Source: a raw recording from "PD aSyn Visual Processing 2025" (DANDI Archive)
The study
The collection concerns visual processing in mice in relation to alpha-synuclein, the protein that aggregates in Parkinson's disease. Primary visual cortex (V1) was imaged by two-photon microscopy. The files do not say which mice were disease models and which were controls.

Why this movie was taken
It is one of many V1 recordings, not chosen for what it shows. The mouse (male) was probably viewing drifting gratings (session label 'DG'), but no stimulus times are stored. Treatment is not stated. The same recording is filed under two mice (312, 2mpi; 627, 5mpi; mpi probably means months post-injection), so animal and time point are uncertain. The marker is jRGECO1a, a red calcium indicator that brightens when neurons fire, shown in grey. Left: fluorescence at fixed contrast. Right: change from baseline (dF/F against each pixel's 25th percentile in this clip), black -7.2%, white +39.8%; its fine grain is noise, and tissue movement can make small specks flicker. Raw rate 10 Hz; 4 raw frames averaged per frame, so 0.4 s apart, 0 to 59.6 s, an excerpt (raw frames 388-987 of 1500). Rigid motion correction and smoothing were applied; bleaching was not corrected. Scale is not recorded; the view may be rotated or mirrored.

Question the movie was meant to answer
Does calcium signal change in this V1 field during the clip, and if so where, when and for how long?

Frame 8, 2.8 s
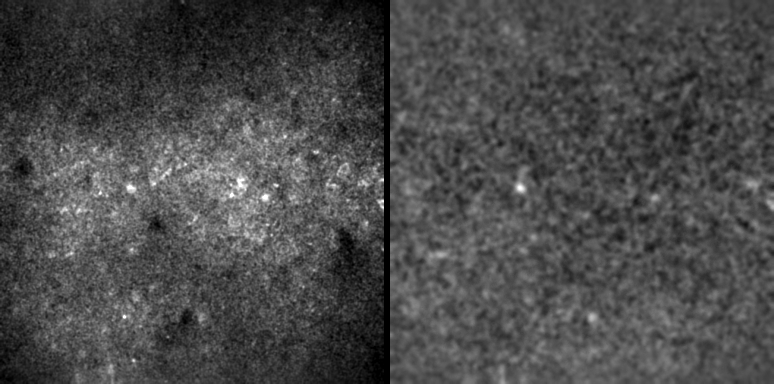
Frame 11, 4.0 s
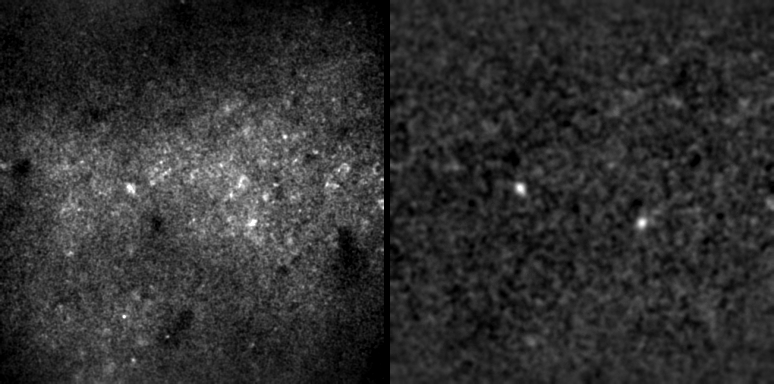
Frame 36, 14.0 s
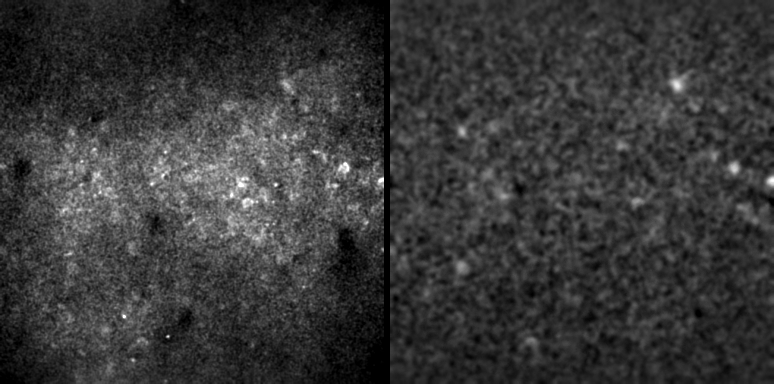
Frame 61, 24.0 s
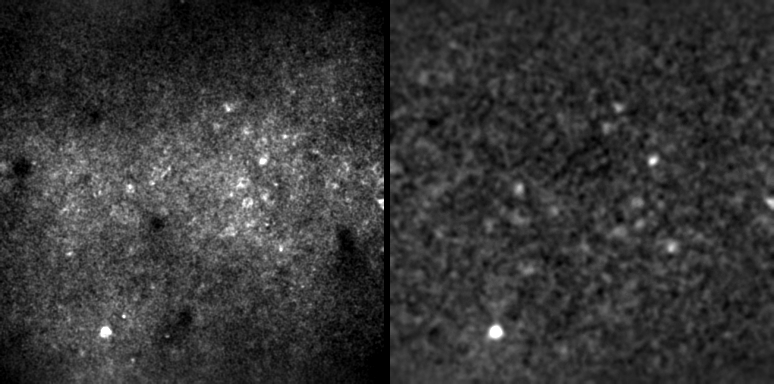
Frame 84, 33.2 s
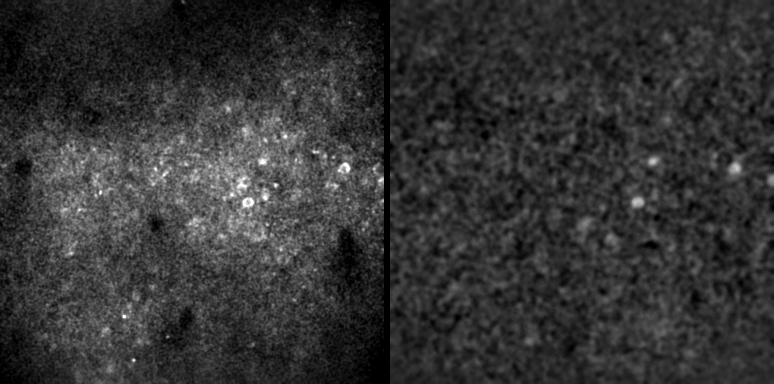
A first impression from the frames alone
The cell's responses to the 4 s cycle shorten until one is missed, then recover abruptly at a joint activation. In the kymograph, the cell's signal at successive lifts gets shorter: about 1.6 s at 2.8 and 6.4 s, 1.2 s at 10.8 s, and about 0.8 s at 14.8 to 23.2 s. It is weak at 26.8 s and nearly absent at 30.8 s. At about 34.8 to 36.8 s it returns as a wide saturated event, when neighbouring cells and slight movement also occur. Durations then shorten again (38.8, 42.8 s), partly recover at 46.8 s, and jump at 50 to 52 s with the next joint activation. Repeated drive is known to cause adaptation in V1, and arousal or locomotion to raise gain. Inference: slow adaptation of a repeatedly driven cell, with gain reset by brief state changes. Random trial-to-trial variation, saturation of the display and motion remain alternatives.

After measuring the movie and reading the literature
One visual cell's replies vary, miss once
In one minute of film, one nerve cell in mouse visual cortex brightens about every four seconds, with replies that range from long to almost none and were largest in two of three moments when many neighbours also fired; this does not show that the cell tires and is then reset.

The tests that would settle this finding, against stimulus order, running or pupil and over all 1500 raw frames, could not be run. The claim that can be checked here, that joint activations restore the cell, holds in only 1 of its 3 joint events.

The mid-tissue cell is a real, strongly active neuron. It brightens on a 4.0 s rhythm that the whole field shares, probably the grating presentation, although no stimulus times are stored. The main landmarks hold. The first two responses are long, 1 of 14 cycles (30.8 s) is almost missed, and the three broadest events fall in the three cycles with most other cells active. They survive neuropil subtraction and are not due to lateral motion, which stays below 0.4 px.

Progressive shortening is weaker. The kymograph is clipped, with up to 97% of the cell's pixels saturated. In measured areas two larger responses are followed by four level ones (37, 37, 32, 39), then one small response and one miss. With the reader's own breaks the decline is nominally significant in every version (p = 0.004-0.015). If breaks are free, only the full-cell area stays below 0.05 (p = 0.012); unclipped pixels and width do not (p = 0.17 and 0.23). The cell was also picked for its look: it has the most negative trend of the 20 most locked cells, and the other 19 centre on zero.

The reset fares worse. Across the three joint events the next response falls, rises and stays equal. Among 20 locked cells here 13 are larger in joint cycles, but only 9 are larger afterwards than before; in the other movies it is 1 of 6 and 6 of 9. Two of the three broad events ramp slowly and the third starts 0.8 s early, whereas 9 of 11 other responses jump within a frame. I infer added activity, its cause untested.

The best explanation is ordinary variability, perhaps with direction tuning, plus population events. Against it, the cell is the least variable of the 20 locked cells (CV 0.47), and 4 of 9 locked cells in one other movie never miss a cycle.

Processing could have shaped parts of the pattern. Averaging four frames limits durations to 0.4 s steps, saturation flattens peaks, and the 60 s excerpt gives one run of decline and one miss, so chance cannot be averaged out. None of these would create a missed response.

The nearest paper opened, PMC8873261, already reports depressing V1 cells and locomotion gain; PMC11289260 reports more sustained responses in active states. Skipping and reset would be the new part, and they are not supported. The source paper was not found.

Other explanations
1. Slow adaptation with gain reset by brief state changes (about 12%). For: fixed-break decline; response at 38.8 s elevated after the 35 s event; rho = -0.54 to -0.66 against cycles since a joint event. Against: reset in 1 of 3 events; level across cycles 3-6; not robust for unclipped pixels or FWHM with free breaks; this cell has the most negative trend of the 20 most locked cells, the other 19 have median rho +0.08, and only 2 of 20 are below -0.5 in the objective test. No behaviour or stimulus record.
2. Direction tuning as the main cause of the miss (overlaps the leading account, about 30% within it). Trial patterns give weak, inconsistent hints of repeats: main p = 0.03 at lag 11, 0.054 at lag 4; other2 p = 0.004 at lag 3; other3 p < 0.0005 at lag 8; uncorrected over 11-12 lags. Cell 0 at an 8-cycle lag: r = 0.35, n = 6.
3. Display saturation making the whole pattern (about 5%): the miss and the broad events survive in unclipped pixels.
4. Motion or focus (about 4%): lateral shift under 0.4 px, one compact soma; z-motion not measurable.
5. Neuropil contamination (about 2%): survives subtraction at 0, 0.7 and 1.0.

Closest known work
Nearest, PMC8873261 (passages opened): awake mouse V1, 10 s drifting gratings; some pyramidal cells depress and others sensitise; locomotion raises gain. Same: V1 gratings, depressing cells, state gain. Differs: adaptation within one long stimulus, 1896 cells, running measured; here one cell across 4 s cycles. What would be left as new is skipping a cycle and being reset by a population event, and that is what is not supported.
PMC11289260 (passages opened): V1 responses shift from transient to sustained in locomotion. Same: broader responses in an active state. Differs: electrophysiology, known state.
PMC8643497 (passages opened): alpha-synuclein-seeded mice, somatosensory cortex, raised activity and synchrony. Differs: area, indicator; no cycle-by-cycle adaptation in the passages read.
PMC3789212 (abstract only): contrast adaptation in mouse V1.
PMC5030095 (abstract only): locomotion raises V1 pyramidal visual responses.

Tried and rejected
Screen light leak as the source of the 4 s lift: dark regions also rise (about 8-14 units), so an additive part of the field-wide lift is possible, but the cell's events survive local subtraction. Exact stimulus repeats: inconsistent hints. Lag-1 correlation of the cell's areas is near zero (-0.13, p = 0.59), but drops at joint events lower it, so it is a weak test against a sawtooth. Windows of 2.8 s or longer were dropped because they take the 28.8 s event into the 26.8 s cycle. Not tested: whether the movie filed under mouse 312 holds the same cell.

